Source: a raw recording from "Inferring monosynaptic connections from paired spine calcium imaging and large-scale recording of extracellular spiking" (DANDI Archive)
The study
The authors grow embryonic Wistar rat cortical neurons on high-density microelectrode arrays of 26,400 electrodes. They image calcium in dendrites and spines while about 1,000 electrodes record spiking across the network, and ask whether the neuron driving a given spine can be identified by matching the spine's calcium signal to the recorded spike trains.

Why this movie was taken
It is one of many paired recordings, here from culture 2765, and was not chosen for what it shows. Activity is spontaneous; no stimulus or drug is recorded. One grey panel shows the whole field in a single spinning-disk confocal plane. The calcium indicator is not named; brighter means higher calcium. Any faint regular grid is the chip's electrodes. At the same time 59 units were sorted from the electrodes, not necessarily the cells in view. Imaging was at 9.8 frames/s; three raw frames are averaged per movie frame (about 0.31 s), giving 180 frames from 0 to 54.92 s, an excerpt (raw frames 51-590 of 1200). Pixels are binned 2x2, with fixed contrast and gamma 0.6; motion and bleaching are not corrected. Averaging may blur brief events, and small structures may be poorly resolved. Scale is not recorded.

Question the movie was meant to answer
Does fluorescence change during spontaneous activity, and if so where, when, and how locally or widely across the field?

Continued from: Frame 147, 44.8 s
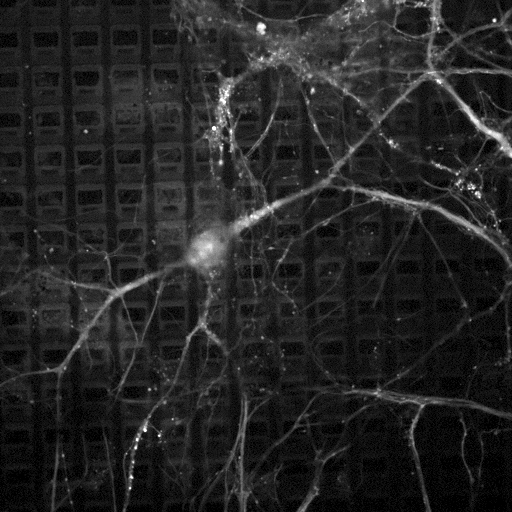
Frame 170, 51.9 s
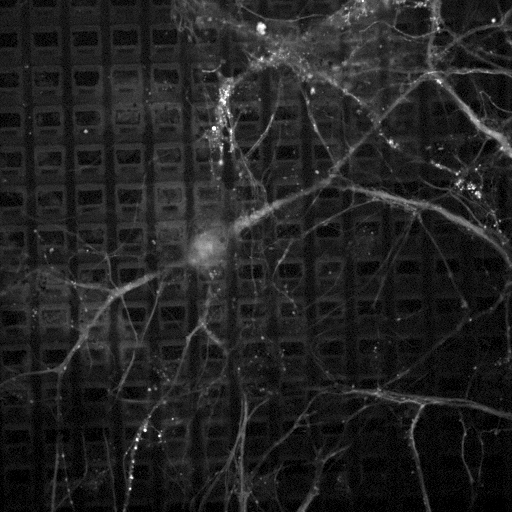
The neuron fired two more events after clearing the 44.2 s burst, then returned to rest. The first built over three frames, from 46.3 to 46.9 s, until the soma stood about 110% and the opposite dendrites about 125 to 180% above rest. The upper-right dendrite stayed nearly level until 46.6 s and then jumped to about 70%, with the lower right rising by about a third at most. As at 31.6 to 32.5 s, this cell rose first and the neighbour joined late, which fits a short spike train followed by wider recruitment. The thin process crossing the opposite dendrites peaked last too, at 46.9 s, and outlasted them at 47.2 s.

The second event, at 49.1 to 49.4 s, raised the soma by about 65% and the dendrites by about 50 to 95%, with the neighbours rising only about 15 to 25%. The array recorded peaks at 46.7 and 49.1 s, so both events were shared with other cells. Points on the proximal trunk rose and fell with the shaft both times, giving no evidence of spine-confined input. Firing about 2 and 5 s after a shared burst shows that any after-hyperpolarization or synaptic depression did not keep this cell silent for long. By 51.9 s clearance had brought it close to rest.

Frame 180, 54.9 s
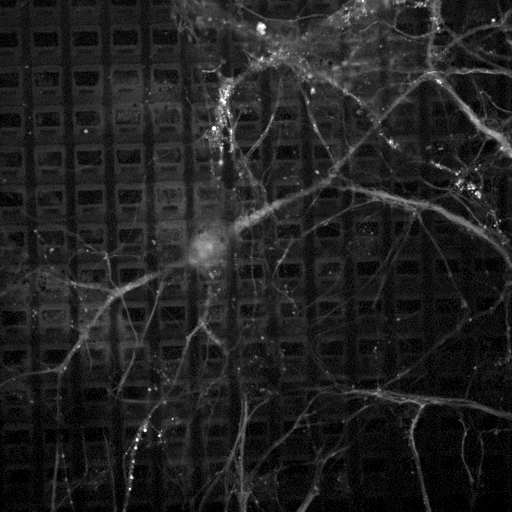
The neuron and its neighbours stayed at rest for these last 3 s, with no detectable firing, and the array shows no network peak either. Its soma, apical-like trunk, both forks and the opposite dendrites hold the same brightness to within frame-to-frame variation, and the upper-right and lower-right dendrites stay level too. The one local change is at the bend of the thin process crossing the opposite dendrites, where a small spot brightens by about half over the last second, close to the stretch that lit up alone at 36.2 s. A slow local calcium rise or a moving organelle would both fit. The steady soma means the calcium from the 46.9 and 49.4 s events has been cleared.

The resting level of this cell's soma and opposite dendrites is about 10 to 17% lower than at the start, probably from bleaching, so a small calcium build-up could be hidden, but no large one. Over the whole excerpt the clear rises spread through this cell's dendrites, with the neighbours in view joining strongly, late or hardly at all. That pattern points to spiking driven by network activity, and leaves spine-confined input undetected on this cell rather than absent.

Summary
The cultured cortical neuron in view spent most of the movie at rest and fired intermittently with its network. When it fires, back-propagating spikes probably open voltage-gated calcium channels throughout the dendritic tree, while glutamate from partners may add entry through NMDA receptors. Neither source was measured directly.

Calcium rose together in the soma, apical-like trunk, forks and opposite dendrites, with neighbouring dendrites joining strongly, at about 1.5, 11.4, 13.2, 18.1, 23.0, 25.2, 29.1 and 44.2 s. At 4.3 s the upper-right neighbour rose far more than this cell. From 31.6 to 32.5 s and from 46.3 to 46.9 s calcium built up step by step, probably during spike trains, with the upper-right neighbour joining only at the end. Smaller events came at 7.1, 9.5, 16.0 and 39.9 s with the neighbours nearly level, and at 23.9 and 49.4 s with partial recruitment. Every network peak on the array fell within a frame or two of a rise in this field, or during the 31.6 s train, so even events that look solitary were shared with cells elsewhere.

Pumps, exchangers and buffers probably cleared thin dendrites within about a second and the soma more slowly, over several seconds after the long train. The gaps were irregular. By 54.9 s the cell was at rest, at a baseline about 10 to 17% lower than at the start in its soma and opposite dendrites, probably from bleaching.

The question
Yes, fluorescence changes during spontaneous activity, repeatedly and mostly widely. Among the frames shown again, 0.0, 30.4 and 54.9 s show rest or near-rest. At 13.5 s, just after a shared burst, calcium is still raised in this cell's soma and dendrites and in the neighbours. At 39.9 s it is raised mainly in this cell's soma and dendrites, with the neighbours nearly level. The rises therefore range from one cell's tree to much of the network. A few local signals also appeared with the tree quiet: in a short stretch of the thin process crossing the opposite dendrites at 36.2 s, in a thin process below the cell until about 17.2 s, and in one fine thread just before the 44.2 s burst. None can be assigned to a spine of this cell, and averaging, pixel binning and a single focal plane could hide such events. Onset direction within one tree is too fast to follow.

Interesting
First, the soma lags the dendrites: at 18.1, 29.1 and 44.2 s it kept rising for a further frame while thin dendrites were level or falling. Slow filling of a large volume is likeliest, but continued spiking or an out-of-focus soma could contribute. Confidence in the lag is high, in its cause low. Faster imaging focused on both compartments, with somatic patch recording, would test it.

Second, this cell's calcium stayed high from 31.6 to 32.5 s, and the upper-right neighbour joined only in the last frame; the order repeated at 46.3 to 46.9 s. Sustained input from early partners or intrinsic persistent currents could explain it. I am fairly sure of the order, unsure of the cause. Matching units on the array, then blocking glutamate receptors, would help separate these.

Third, the long thin process crossing the opposite dendrites stayed bright at 32.8 s while they dimmed, stayed mostly dim at 39.9 s while they brightened, and had its own local rise at 36.2 s. It is probably another cell's neurite, with moderate confidence. Branches of this cell that respond poorly to few spikes are an alternative, since some cortical pyramidal branches show little calcium entry to single back-propagating spikes but more to bursts [PMC8979587]. Tracing it by sparse labelling, and matching its calcium to sorted spikes, could decide.

